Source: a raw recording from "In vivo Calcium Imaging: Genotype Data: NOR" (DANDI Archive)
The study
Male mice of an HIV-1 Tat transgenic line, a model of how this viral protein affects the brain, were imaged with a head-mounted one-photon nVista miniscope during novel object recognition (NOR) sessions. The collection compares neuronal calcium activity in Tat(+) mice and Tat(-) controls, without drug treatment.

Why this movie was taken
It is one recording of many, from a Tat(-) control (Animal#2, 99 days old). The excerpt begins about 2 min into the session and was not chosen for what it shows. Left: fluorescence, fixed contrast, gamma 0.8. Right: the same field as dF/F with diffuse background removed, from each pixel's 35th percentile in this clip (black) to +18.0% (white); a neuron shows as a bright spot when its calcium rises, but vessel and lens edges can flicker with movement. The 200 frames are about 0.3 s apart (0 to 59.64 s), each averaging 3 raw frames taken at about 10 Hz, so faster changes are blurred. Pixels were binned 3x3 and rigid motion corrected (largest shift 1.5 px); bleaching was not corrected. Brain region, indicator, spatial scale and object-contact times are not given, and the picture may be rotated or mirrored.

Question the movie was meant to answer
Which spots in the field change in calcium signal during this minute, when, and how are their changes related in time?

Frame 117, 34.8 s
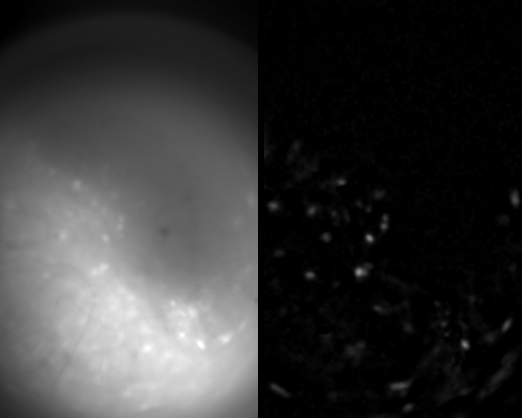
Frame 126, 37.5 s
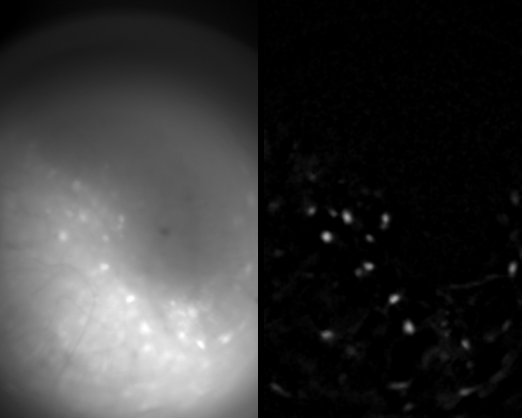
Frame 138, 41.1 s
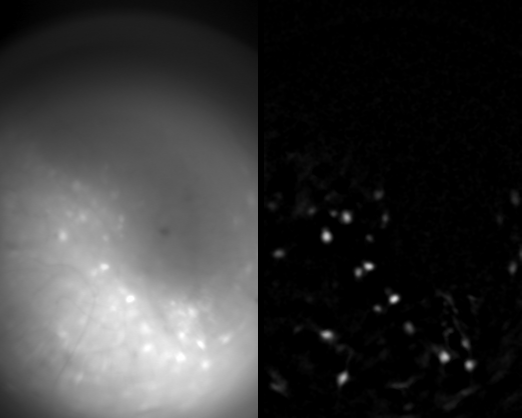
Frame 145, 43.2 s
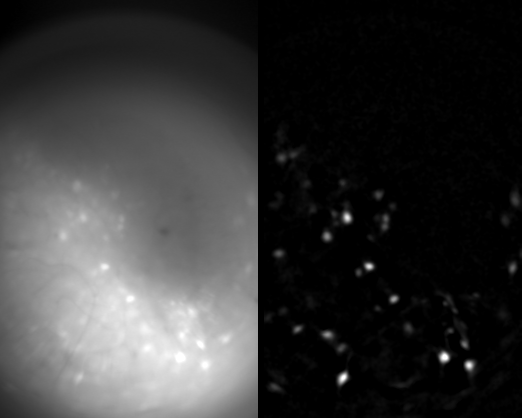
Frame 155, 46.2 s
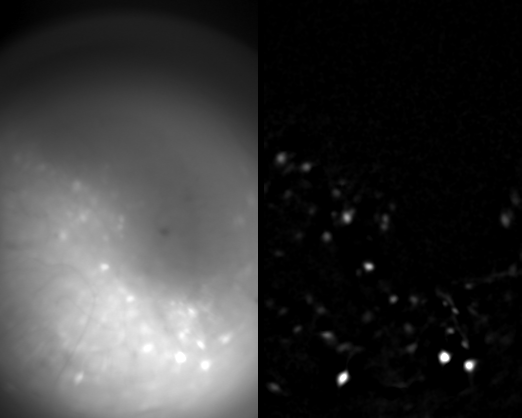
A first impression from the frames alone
The beaded process and its presumed somata have different time courses. Seen: beads along this line are faintly present at 34.8-35.7 s, before the nearby pair leaves baseline near 37 s. At 39.0 s the strand is already well formed while both somata are weak or diffuse. It is strongest around 43-46 s and then thins through 49-54 s, although one or both somata stay near the display limit. The notes say the strand follows the pair. Inference: dendritic calcium could lead and then uncouple from somatic firing, or the strand could be an axon or dendrite of another neuron. An earlier-active cell lies at the strand's lower end at 31-37 s and is a candidate owner. Thin processes also clear calcium faster because of their high surface-to-volume ratio (established).

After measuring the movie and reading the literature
Thin nerve fibre signals faster than nearby cells
A thin fibre beside two active brain cells lights up at about the same moment as they do but reaches its plateau and fades several seconds sooner; whether it belongs to one of those cells, and why it is faster, the movie cannot show.

A thin process beside two strongly active cells was said to brighten before them and fade while they stayed bright. The difference in time course is there, for one strand, two somata and one event. A lead in onset is not, and the cause is untested.

Both soma centres are clipped, so I measured the unclipped flanks and traced the strand row by row. The cleanest strand segment reaches half height at 37.8 s and falls to half at 49.5 s; the somata do so at 42.3 and 42.0 s, and at 55.7 and 57.2 s. Six of seven segments rise and fall earlier than both somata; the seventh, a bright swelling, is as slow as they are. In 31 unclipped cells the flank rises with the centre (median lag 0.0 s, range -1.2 to 1.2), so using flanks does not create the 4 s difference, although fall times vary widely (-9.3 to 2.7 s). Onsets agree to 0-2 frames on the cleanest segments. The beads seen at 34.8-35.7 s belong to other spots and to cell C.

The data preparation matters. Clipping makes the somata look maximal for too long, projection overlays several sources on one line, frame averaging hides leads under 0.3 s, and blur subtraction delays some segment onsets. None of these explains the slower rise of the somata.

Why the strand is faster is open. Faster clearance in a thin process is established in other preparations and fits. My supporting test did not hold: filtering the strand with a 9-11 s exponential reproduces the somata, but so does a synthetic boxcar (R2 0.982-0.984), as do about three of 132 other spots for soma B. Two measurements speak against a size rule: three compact bright cells starting in the same epoch rise and fall quickly, and two small swellings are slow. The strand may equally belong to another neuron active at that time; the line heads for soma B but is weak just above it. A true dendritic plateau cannot be excluded.

A second line-and-spot pair peaks and falls in the same order but is mixed on its rise. Five other movies were opened; the one pair measured was too weak to decide.

The record describes none of this, and no study paper was found. Slower somatic kinetics are in print for layer 5 neurons (PMC6974354), and in freely moving mice cholinergic neuropil precedes somata and decays faster (PMC6338468). What remains is one unowned example, and a caution against reading order of peaks as order of firing.

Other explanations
(1) Dendrite or axon of a different neuron active in the same epoch, with A and B slow because their own firing built up: for, 14 unclipped spots start at 36-38 s and several share the strand's fast course (108,266: 36.9 and 51.2 s), and continuity into B is incomplete; against, the line heads for B. About 0.35. (2) Process of earlier-active cell C: it explains the beads before 36 s, but r(upper strand, C) = 0.10 in frames 113-190 and C's 8 and 32 s events are missing from the upper strand. About 0.03 for the upper strand. (3) True dendritic lead and uncoupling from somatic firing: for, strand near plateau while somata are at ~20%; against, no resolved onset lead. Not excluded without spikes. About 0.06. (4) Clipping, motion, bleaching, background subtraction: clipping exaggerates how long somata look maximal, but the rise difference survives in unclipped flanks and with either background method. About 0.05. (5) Scattered soma light: would be proportional; r(upper strand, B) = 0.30 in frames 113-190. Excluded for the upper strand, not for segments next to the somata.

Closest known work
PMC6974354 (opened at passages): two-photon GCaMP6s in layer 5 neurons of awake mouse V1; states that 'the rise and decay kinetics of calcium events were slower in the soma than in the dendrites'. Same: slow soma, fast process, shared events. Differs: compartments of the same identified neurons, two-photon, many cells. PMC6338468 (opened at passages): microendoscope GCaMP6s in striatal cholinergic interneurons of freely moving mice; neuropil begins to rise 2 s before somatic events and decays faster (median 2.32 against 4.35 s), which the authors attribute to the higher surface-to-volume ratio. Same: one-photon, freely moving, processes lead and fall first. Differs: pooled neuropil, not one visible strand. PMC6428725 (opened at passages): dendritic calcium in CA1 interneurons; the passages read do not address a soma lag. Left as new: only one visible strand in one miniscope clip, with unproved ownership.

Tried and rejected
Early beads as a lead of the strand: rejected, they are other spots and cell C. First mid-strand discs fell on cell C's process; replaced by row-by-row ridge tracing. The 18-21 s rise in the upper strand ROI comes from a separate round spot and a different arc. Low-pass fit as evidence for ownership or clearance: rejected, synthetic boxcars and other cells fit too; deconvolved-soma match (r 0.90-0.96) has the same weakness; best lag for A was +1.2 s, not 0. 'All bulky cells are slow': rejected. Line at upper right with cell (252,268): 0.2-0.6%, too weak. Replication in rec_16121955: too weak. Soma centres: clipped.

